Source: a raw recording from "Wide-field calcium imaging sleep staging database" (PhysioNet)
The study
A collection of GCaMP recordings from 12 mice at 16.81 Hz, which the authors scored in 10 s epochs as wake, NREM sleep, REM sleep or artefact. As its name says, it is a sleep-staging database.

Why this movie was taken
It is one minute of one of many recordings, from mouse Ms8, picked to include a change of scored state if there was one, not for what the images show. The authors' scores are NREM for 0-30 s and REM for 30-60 s. It is live widefield imaging of the whole dorsal cortex in a single view, front apparently up; single cells are not resolved. Grey level reports GCaMP signal relative to baseline: mid-grey is baseline, white +3.0%, black -3.0%, with one contrast throughout; outside the brain is black. The whole-brain mean appears to have been removed, so shared slow waves are hidden and regions can look opposed. The 504 frames cover 0 to 60 s, about 0.12 s apart, each the mean of 2 and enlarged 4-fold. Scale, genotype and any treatment are not given.

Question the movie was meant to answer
How does the spatial pattern of relative calcium signal across the dorsal cortex behave over this minute, and does it differ between the scored states?

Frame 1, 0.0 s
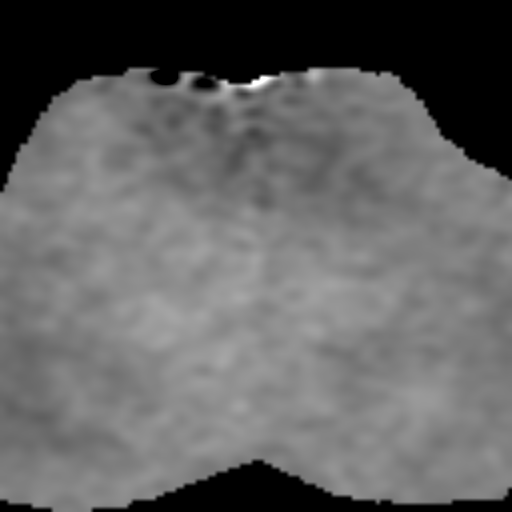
The mouse's dorsal cortex fills the view, with frontal and motor areas at the front, somatosensory areas to the sides, and retrosplenial and visual areas toward the back, on both sides of the midline. GCaMP brightens when calcium enters active neurons, so each patch reports the pooled spiking and synaptic drive of many cells and their processes. In NREM sleep generally, thalamocortical networks alternate between depolarised up states and silent down states, producing slow waves that often travel across cortex. In REM, cholinergic drive usually suppresses that alternation and activity becomes more regional. This minute, scored NREM then REM, lets us ask whether the spatial pattern changes with state. Because the whole-brain mean has apparently been removed, only departures from the shared rhythm remain.

The cortex is now in scored NREM and only weakly differentiated. Medial frontal cortex on both sides sits modestly below baseline, while central and medial posterior cortex is slightly above it, as if frontal networks were relatively quieter at this instant, perhaps in a different phase of a slow wave. One frame cannot establish a wave or its direction. The extreme values hugging the front edge are probably vessel or edge artefact rather than neuronal activity.

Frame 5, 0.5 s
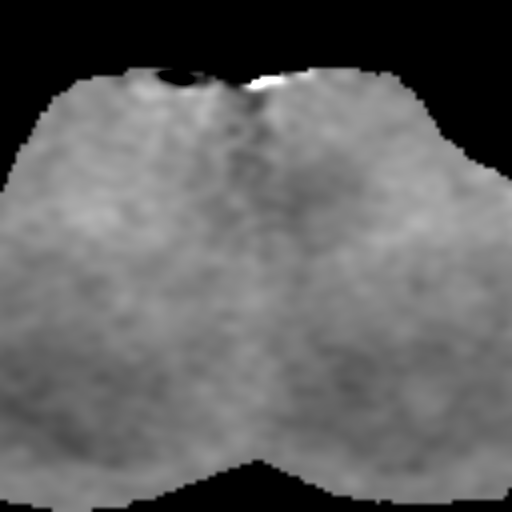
Activity is now divided along the front-to-back axis, with anterolateral cortex, probably motor and anterior somatosensory areas, relatively more active than posterolateral cortex, which includes visual areas. The frontal areas on either side rise slightly above baseline as both posterior flanks fall below it. This arrangement appears within about 0.1 s, weakens near 0.4 s and is clearest now, so it fluctuates without a steadily advancing front. Its rough mirror symmetry suggests that the hemispheres are coordinated, probably through callosal and shared thalamic input.

In NREM, such a contrast could arise when frontal networks enter an up state earlier, or more strongly, than posterior ones. With the mean removed, however, the posterior cortex may simply be rising less, not falling silent. Medial frontal cortex stays low, now mostly near the midline and partly to one side; the fine, flickering midline component may come from the overlying sinus or slight motion, which weakens my earlier reading of it as purely neuronal.

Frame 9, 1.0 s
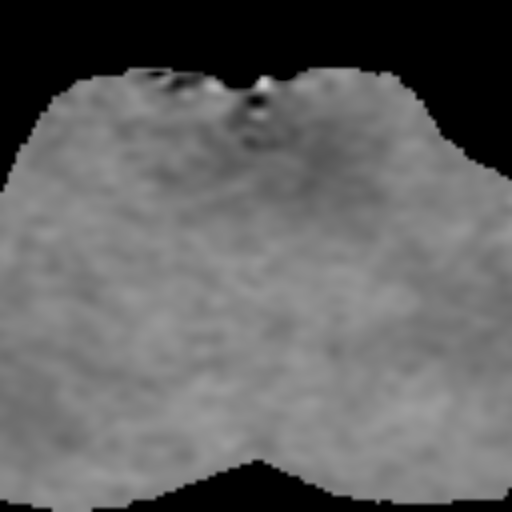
The front-to-back division lasts only a few hundred milliseconds before the cortex returns to a nearly uniform state. Anterolateral motor and somatosensory cortex stays relatively active through 0.7 s, when the contrast is at least as strong as at 0.5 s. It then fades by 0.8 s and is almost gone now, while the posterior flanks recover to about baseline, one lateral edge lagging slightly. Both regions converge in place, without a visible travelling front. In NREM this could mean that posterior networks caught up with an up state, or that anterior ones left it. With the mean removed, a flat map could hide either shared activity or shared silence.

Medial frontal cortex does not converge: its dip broadens across both sides, stronger on one, resembling the pattern at 0 s. The smooth off-midline part persists throughout, so it is more plausibly cortical than the flickering midline streak, though a slow blood-volume contribution remains possible.

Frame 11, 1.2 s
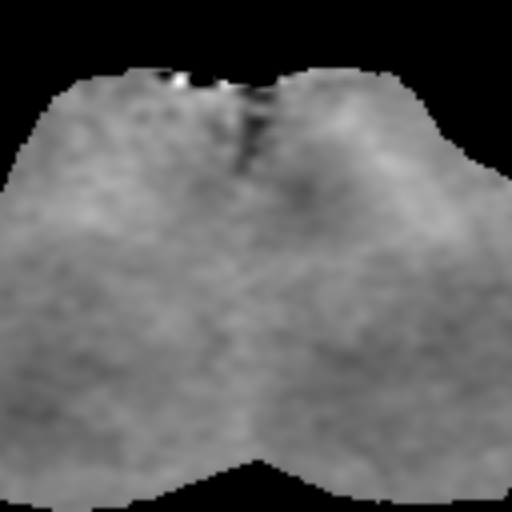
Anterolateral cortex is becoming relatively active again on both sides, restoring the front-to-back division seen around 0.5-0.7 s. The rise starts by 1.1 s, while much of the posterior cortex is still near baseline. By 1.2 s it has sharpened on one side into an oblique band, probably along motor and anterior somatosensory cortex, and both posterior flanks have dropped. The posterior midline, probably retrosplenial cortex, stays nearer baseline.

The return after roughly 0.6 s would fit delta-range slow waves of NREM repeatedly engaging the same networks, but two episodes do not establish a rhythm. The later posterior drop could be real local quieting, or mean removal exposing posterior networks that did not join an anterior rise.

The medial frontal dip is still broad at 1.1 s, then shrinks to a focus lying further back on one side. Neighbouring frontal networks probably recovered around it, so the apparent shift need not be a travelling wave.

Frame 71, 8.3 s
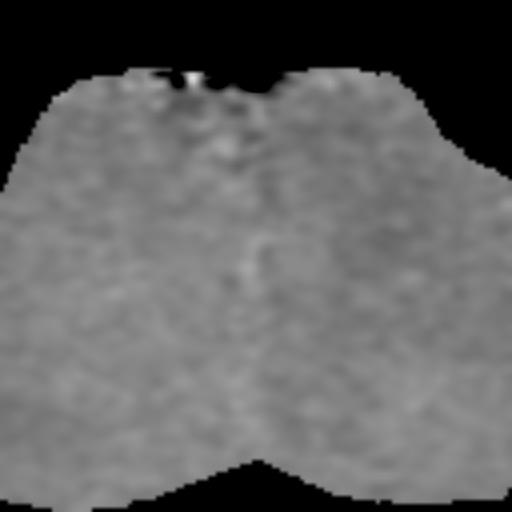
Cortical networks keep rebuilding the same front-to-back division in scored NREM, in surges about 0.4-1.3 s apart, then lose it by the end of this interval. In surges near 2.7, 3.3, 4.7, 5.0, 6.0, 6.7 and 7.4 s, anterior cortex rises as both posterior flanks, probably visual and posterior parietal cortex, fall. The contrast is among its strongest at 4.7 and 7.4 s and almost vanishes near 6.3 and 7.1 s, so the posterior low is not one sustained state. This pace fits delta-range slow waves, though mean removal hides whether posterior cortex truly quietens.

The active partner varies: anterolateral motor and somatosensory cortex leads at 4.7 s, medial central cortex at 5.2-5.4 s, and frontal with anterolateral cortex at 7.4 s. Successive slow waves therefore probably recruit different anterior networks against a recurring posterior low.

At 8.3 s one anterolateral region is slightly low while posterior cortex is at or just above baseline, a weak hint of reversal; cortex may be more synchronised or simply quieter. The broad medial frontal dip returns for about half a second around 2.3 s, so it is a recurring, local event rather than a lasting frontal state.

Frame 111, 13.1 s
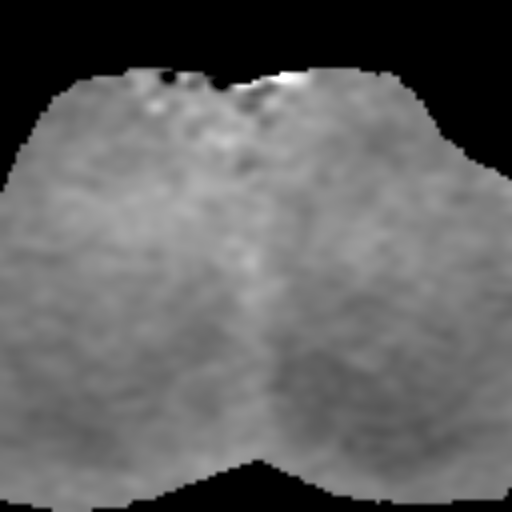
The cortex reverses its front-to-back division twice and restores it between, all within scored NREM, so opposite patterns can occur without a scored change of state. After a brief anterior surge at 8.9 s, the weak hint of 8.3 s becomes a clear reversal from 9.4 to 10.0 s: posterior cortex on both sides, probably visual and parietal, is relatively active while anterolateral motor and somatosensory cortex is low, more so in one hemisphere. Anterior cortex partly returns by 10.4 s, then at 11.3-11.6 s posterior cortex leads again, as strongly, with medial frontal and anterolateral cortex low on both sides. Anterior cortex edges back at 11.9 s, the map is nearly flat near 12.5 s, and at 13.1 s anterior cortex is high and the posterior flanks low, again unequally between hemispheres.

Slow waves probably engage anterior and posterior networks with varying timing or strength. Each swap happens in place within a few tenths of a second, with no front seen crossing, and mean removal exaggerates the opposition. In other mouse work, NREM cortex also swings between an occipital, REM-like pattern and its opposite [PMC9653484]. The low now reaches close to the midline, sparing only a narrow strip, so that strip may be sinus rather than the retrosplenial cortex I suggested at 1.2 s.

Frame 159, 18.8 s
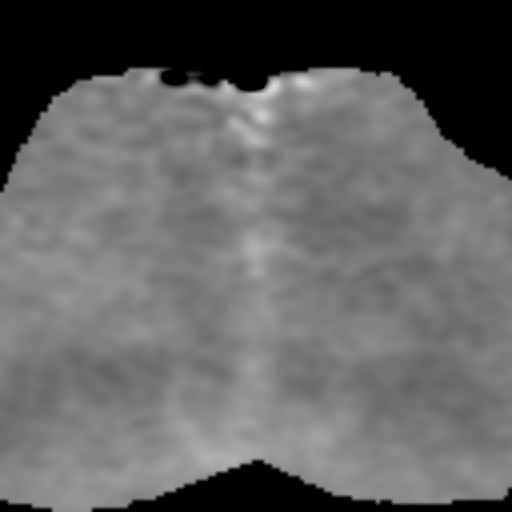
Cortical networks build up the front-to-back division, hold it without a break for over 4 s, then let it weaken and flicker, still in scored NREM. Frontal and anterolateral cortex, probably motor and anterior somatosensory, is most active on both sides from about 14.6 to 16.5 s, while both posterolateral flanks, probably visual areas, are lowest. The deeper low switches hemisphere between 13.1 and about 14 s, so the asymmetry is not a fixed property of one side.

The low then reorganises. At 16.9 s it extends forward into central cortex beside the midline, while posteromedial cortex recovers. The division almost disappears at 18.0 s, returns at 18.2-18.7 s with a frontal surge, and drops out again at 18.8 s, when frontal-central cortex is slightly low and only weak flank lows remain. This looks like regions recovering at different times more than a low passing forward, because anterior cortex re-enters in between.

Because the posterior low persists throughout 13.1-17.9 s while its depth fluctuates, a slower change in network excitability probably biases successive slow waves, though a blood-volume contribution is possible. Mean removal still hides whether posterior cortex truly quietened.

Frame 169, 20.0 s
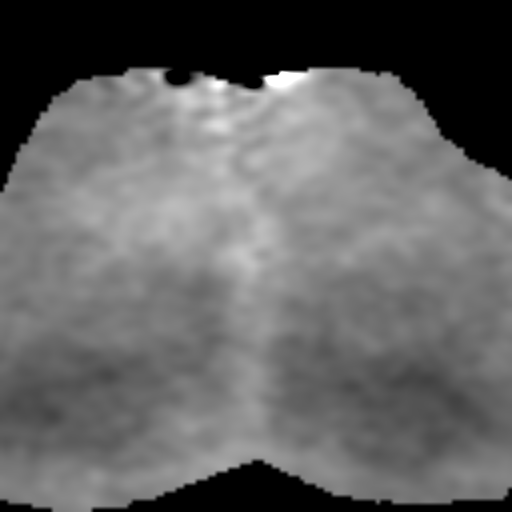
Cortical networks rebuild the front-to-back division within 1.2 s, medial frontal cortex joining the active side last. By 19.1 s anterolateral cortex on both sides, probably motor and anterior somatosensory, is relatively active, while a medial frontal patch in one hemisphere drops. That patch deepens and spreads at 19.2 s, with a weaker partner across the midline, then fades by about 19.7 s. By 20.0 s much of frontal cortex is above baseline and both posterolateral flanks, probably visual areas, are at their lowest of this interval.

The brief, focal dip resembles the one at 1.2 s and could be a local down state in NREM, which frontal networks leave before joining the next up state. The central part of the low eases as the posterior part deepens, hinting at a backward-moving slow wave, but one flank was already low at 19.1 s, so staggered recovery fits too. The midline strip keeps sharp edges while its neighbours change, which favours the sinus.

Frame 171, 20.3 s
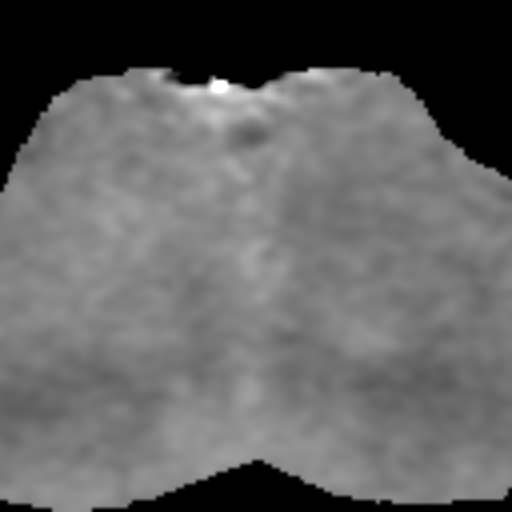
Cortical networks hold the front-to-back division until 20.2 s, then lose most of it within about 0.12 s. At 20.2 s frontal and anterolateral cortex is still relatively active, and the low still covers the posterior flanks and reaches forward to central cortex. By 20.3 s both sides of that border have moved toward baseline together and in place, leaving weak lows along the posterolateral flanks, probably visual areas. No front is seen crossing between them.

This speed is too fast for blood volume alone and favours neurons. Calcium signals generally rise faster than they decay, so posterior networks probably joined an up state, while mean removal lowered the anterior signal. Synchronous anterior shutdown remains possible.

One medial frontal region is now slightly low, perhaps the start of another local dip. The small dark spot at the front midline probably reflects a vessel or motion. The midline strip changes little as its neighbours rise to meet it, again favouring the sinus.

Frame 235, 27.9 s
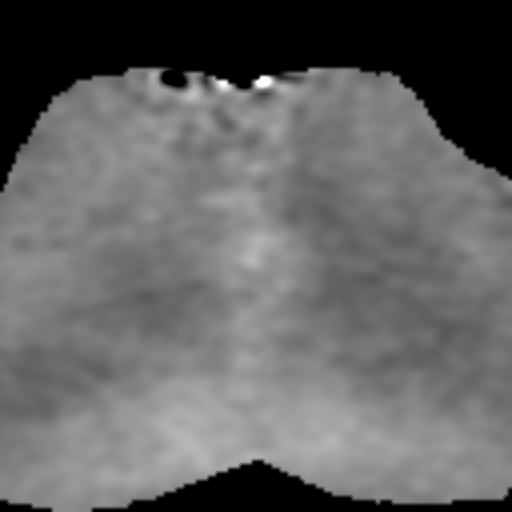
Posteromedial cortex, probably retrosplenial and medial visual areas, becomes relatively active on both sides as NREM nears its scored end. Until about 24 s the old division comes and goes: frontal cortex surges near 20.8, 22.8 and 24.0 s with posterior cortex low, but posterior cortex takes a brief lead at 22.3-22.5 and 23.7 s, when lateral frontal cortex dips on both sides. From about 25 s posteromedial areas stay above baseline, then brighten and widen through 27.9 s, while central cortex, probably somatosensory and posterior motor, falls. One posterolateral flank stays low.

In other mouse work, retrosplenial and visual cortex dominate REM, and that pattern becomes steadily more frequent over the 20 s before REM [PMC9653484]. This could therefore be an early shift toward REM, within the resolution of 10 s scoring. The same work finds the pattern in ordinary NREM too, and posterior cortex led at 9.4-10.0 s without a scored transition, so it may be another NREM fluctuation; its persistence for seconds is what sets it apart. The rise reaches well beyond the midline sinus, favouring cortex, but its slow build-up leaves room for blood volume. With the mean removed, central cortex may simply lag a posterior increase.

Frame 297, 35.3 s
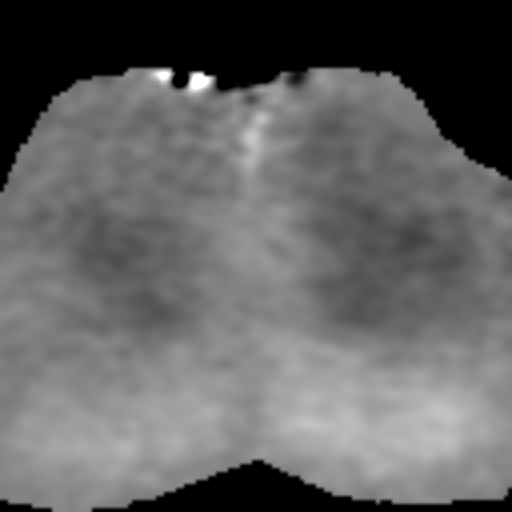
Posterior cortex remains relatively active for most of the passage from scored NREM to REM, with no abrupt change of pattern at 30 s. At 29.1 s posteromedial and midline cortex are high, while lateral central cortex on both sides, probably somatosensory, is low. One low has a sharp curved border, perhaps following an areal boundary. The contrast softens at 30.4 s, but central lows remain on both sides at 31.6 and 32.8 s. Lateral posterior activity sinks to baseline at 32.8-34.1 s, when one posterolateral flank dips again and medial frontal cortex leads, more in one hemisphere; posteromedial cortex stays high. By 35.3 s posterior activity spreads laterally through probable visual areas on both sides, as the somatosensory low deepens.

This persistence strengthens the idea that the rise at 27.9 s was an early shift toward REM. Cholinergic drive may now favour retrosplenial and visual networks while somatosensory networks stay relatively quieter, although the pattern still fluctuates. Mean removal could create part of the central low, and blood volume, which rises for tens of seconds in mouse REM [PMC7758068], could also contribute.

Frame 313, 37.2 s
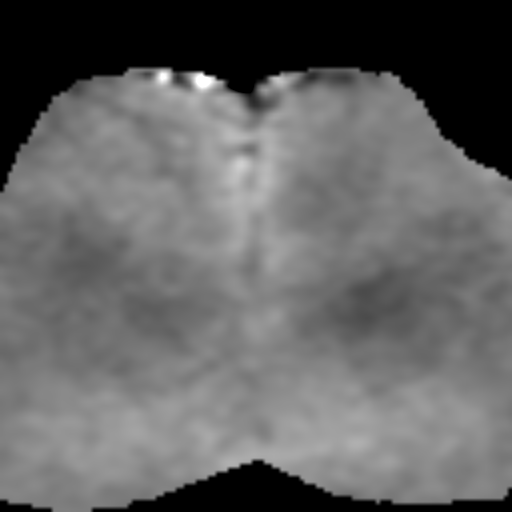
Visual cortex on both sides stays strongly active relative to the rest for more than a second in scored REM, then loses more than half of its lead within about 0.4 s. The two posterior areas are brightest around 35.9-36.3 s, opposed by lows in lateral central cortex, probably somatosensory. The hemisphere with the brighter visual signal also has the deeper low. From 36.6 s frontal cortex begins to recover, and between 36.9 and 37.2 s medial frontal and anterolateral cortex rises while visual areas fall, though they remain clearly above baseline. The remaining lows lie further back, because their anterior part recovered.

REM probably sustains visual networks through cholinergic and thalamic drive, with shorter episodes of frontal recruitment on top. The quick exchange favours neurons over blood volume, but a frontal rise alone would lower the visual signal through mean removal. The activity extends close to the midline on both sides, about as strong there as further out, so it probably includes lateral retrosplenial and medial visual cortex; only a narrow midline strip is darker, where the sinus may mask retrosplenial signal.

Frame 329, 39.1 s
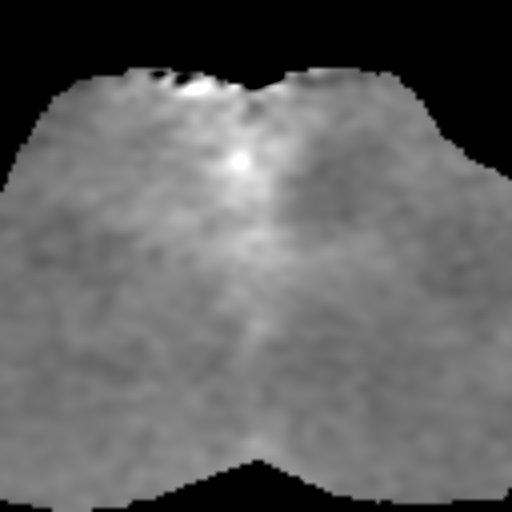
Medial frontal cortex, probably anterior cingulate and secondary motor areas, takes over as the most active region within scored REM. Between 37.6 and 37.8 s it brightens along the midline while visual cortex falls from above baseline to about baseline. The medial activity then outlasts that exchange, through 39.1 s, while visual areas regain only a slight lead over lateral cortex at 38.2-38.8 s. Lows in lateral central cortex, probably somatosensory, ease by 38.5 s, so the map becomes medial-versus-lateral more than front-versus-back.

REM networks probably alternate between visual and medial frontal recruitment, though mean removal could exaggerate the exchange. The activity is lopsided: frontal cortex beside the midline in one hemisphere is relatively low by 38.8-39.1 s. The compact bright focus may partly reflect a vessel, sinus or motion, but the broader activity around it is more plausibly cortical.

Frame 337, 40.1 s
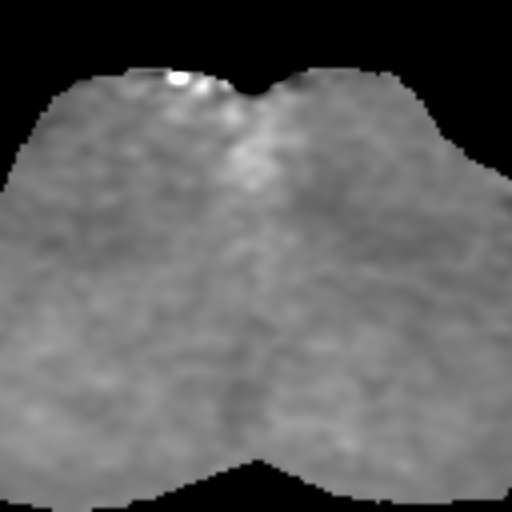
Medial frontal cortex, probably anterior cingulate and secondary motor areas, keeps trading weight with visual networks, still in scored REM. It weakens by about half near 39.4 s, recovers to its full strength by 39.8 s, when it reaches back toward central cortex, and by 40.1 s has dropped again to a weaker frontal remnant. Visual areas move the opposite way: slightly up at 39.4 s, back at baseline by 39.7 s, and slightly above baseline on both sides by 40.1 s. This supports alternating recruitment on a scale of a few tenths of a second, although mean removal makes a frontal decline look like a visual gain.

The one-sided low beside the midline strengthens and spreads laterally at 39.2-39.5 s, then softens into weaker central lows on both sides, probably motor and somatosensory cortex. This suggests a transient hemispheric imbalance.

The compact frontal focus flickers and is gone by 40.1 s, so vessel pulsation or motion may contribute to it. The posterior midline stays near baseline as its neighbours rise, consistent with sinus.

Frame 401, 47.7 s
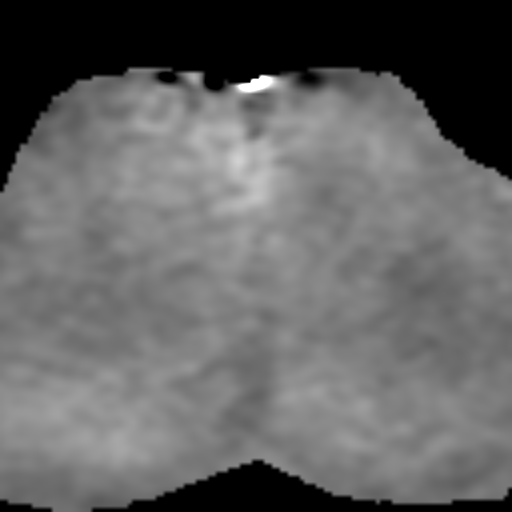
Medial frontal and visual networks are now usually both above baseline in scored REM, yet they still trade weight sharply. Medial frontal cortex, probably anterior cingulate and secondary motor areas, is high through most of the interval. Visual areas rise at 40.4-40.8 s and then keep only a weak lead until 43 s. At 43.1 s frontal and medial central cortex surge together; within about 0.4 s, by 43.5-43.7 s, visual cortex jumps on both sides, anterolateral cortex falls to its lowest, and most of the medial frontal lead is lost. Medial frontal activity then returns, and from 43.9 to 47.0 s the map is medial frontal plus visual against lateral central cortex, probably somatosensory, with visual peaks such as 45.9 and 46.8 s matching frontal dips. By 47.7 s visual activity has weakened, more in one hemisphere.

REM drive probably supports both networks over seconds while shifting between them in tenths of a second, with sensory input gated, though mean removal forces some of this opposition and may deepen the somatosensory low. The swap at 43.5 s is too fast for blood volume alone. The posterior midline darkens slowly, and by 46.4 s a thin dark branch runs from it like a vein, so blood may mask retrosplenial signal and add to slow changes elsewhere.

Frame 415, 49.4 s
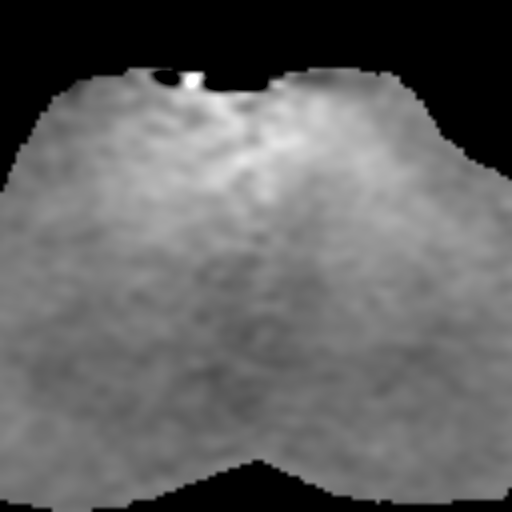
Frontal cortex takes over from visual cortex on both sides, bringing a front-to-back division like that of NREM into scored REM. Medial frontal cortex, probably anterior cingulate and secondary motor areas, strengthens first, by 48.0 s, while visual areas lose their slight lead by 48.5 s. Frontal activity widens at 48.5 s, weakens at 48.8 s, then returns and spreads across both hemispheres by 49.4 s. The frontal area beside the midline that stayed low through 48.5 s partly joins, mainly in its anterior part. This stepwise recruitment within a few hundred milliseconds favours neurons over blood volume alone.

The low moves from lateral central cortex, probably somatosensory, to medial central and posteromedial cortex by 49.1 s, with weaker lows on the flanks by 49.4 s. It extends well beyond the sinus, so parietal and retrosplenial networks probably participate, although mean removal could produce it from the frontal rise. This could be a burst of frontal recruitment within REM or a brief NREM-like episode; the map alone therefore does not identify the state.

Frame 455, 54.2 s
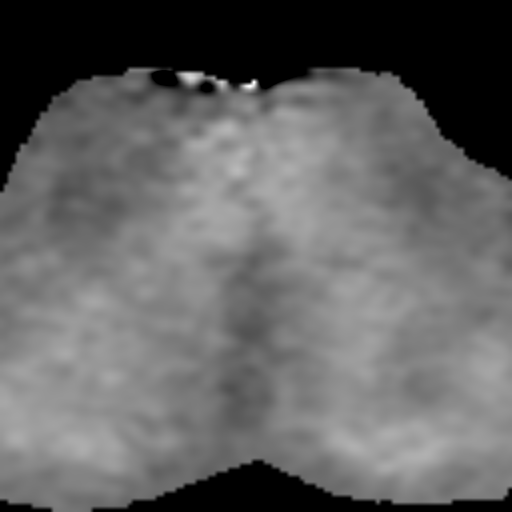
Frontal and motor networks keep the front-to-back division for about 4.5 s, then swap it for its opposite within about 0.3 s, all in scored REM. The division is weaker at 50.2 s, stronger from 50.4 to 51.8 s and sharpest at 53.3 s. Meanwhile central cortex, probably somatosensory, joins the active side, earlier in one hemisphere, so the low retreats to posterior parietal and visual areas. Between 53.8 and 54.0 s visual cortex rises above baseline on both sides and anterolateral cortex falls, while medial frontal cortex keeps a reduced lead through 54.2 s.

This is not quite the NREM division: at 13-17 s medial frontal and anterolateral cortex were about equally raised, whereas here medial frontal cortex leads by about twice as much, and posteromedial cortex is as low as the visual flanks. Repeated motor and somatosensory recruitment during phasic REM, with twitches unseen here, a brief arousal, or an NREM-like intrusion missed by 10 s scoring would all fit. The return of the visual-plus-medial-frontal pattern of 43.9-46.4 s suggests that REM networks revisit preferred configurations. Blood volume alone would hardly reverse so fast, but mean removal may exaggerate the swap. The dark posterior midline probably includes sinus, although its width could include retrosplenial cortex.

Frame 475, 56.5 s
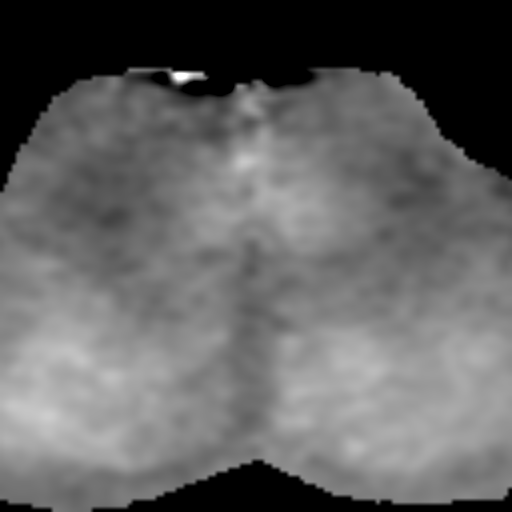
Medial frontal networks, probably secondary motor and anterior cingulate cortex, surge three times on both sides and then yield the lead to visual and posterior parietal cortex, all in scored REM. The surges come at about 54.6, 55.3 and 55.8 s, each rising and falling within a few tenths of a second, while visual cortex dips slightly each time. At 55.3 s the active frontal areas form nearly mirror-image patches beside the midline, each with a fairly crisp curved rear border that may follow an areal boundary or a vessel. After the third surge frontal activity weakens; posterior cortex is moderately high at 56.1-56.3 s and jumps on both sides at 56.5 s, while anterolateral cortex, probably motor and anterior somatosensory, falls to a strong low.

The frontal areas keep a smaller lead near the midline, so the two networks overlap with shifting weight rather than strictly alternate. Callosal and shared thalamic input probably coordinate the hemispheres, as REM drive favours visual networks again. The repeated subsecond frontal surges favour neurons, but mean removal may create the small visual dips and deepen the anterolateral low.

The posterior midline low narrows to a sharp line by 55.3 s, which suggests a fixed sinus beside retrosplenial cortex whose signal varies.

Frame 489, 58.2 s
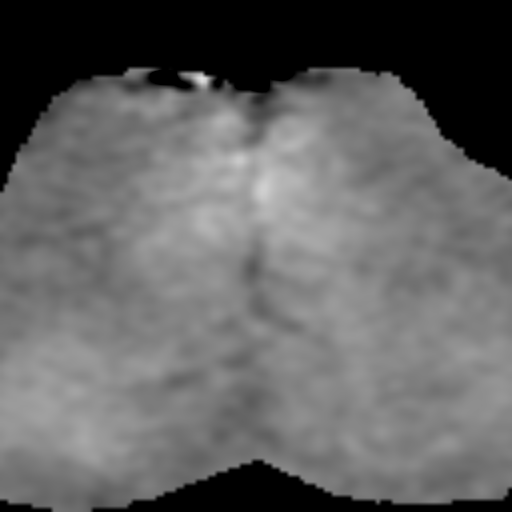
Visual and medial frontal networks stay jointly active against anterolateral cortex for about a second of scored REM, then the cortex becomes much more uniform. Visual and posterior parietal areas stay high on both sides through 57.4 s, while the anterolateral lows, probably motor and anterior somatosensory cortex, are deepest at 57.1-57.4 s. Medial frontal cortex, probably secondary motor and anterior cingulate, then strengthens at 57.6 s, more in one hemisphere, with visual areas still high. This co-activation supports overlap over alternation.

Between 57.6 and 58.2 s the anterolateral lows fill in while visual areas fade, leaving a medial frontal lead and a one-sided posterior remnant. Anterolateral networks probably rejoined shared activity as REM drive to visual cortex waned, but mean removal cannot distinguish that from a general quieting.

Thin dark branches join the posterior midline throughout, clearest near 57.6-57.9 s, probably veins draining to the sinus. Their lasting darkness fits a raised blood volume, which grows large in mouse REM [PMC7758068], with pulsation or slight motion varying their sharpness, so part of any slow signal here may not be neuronal.

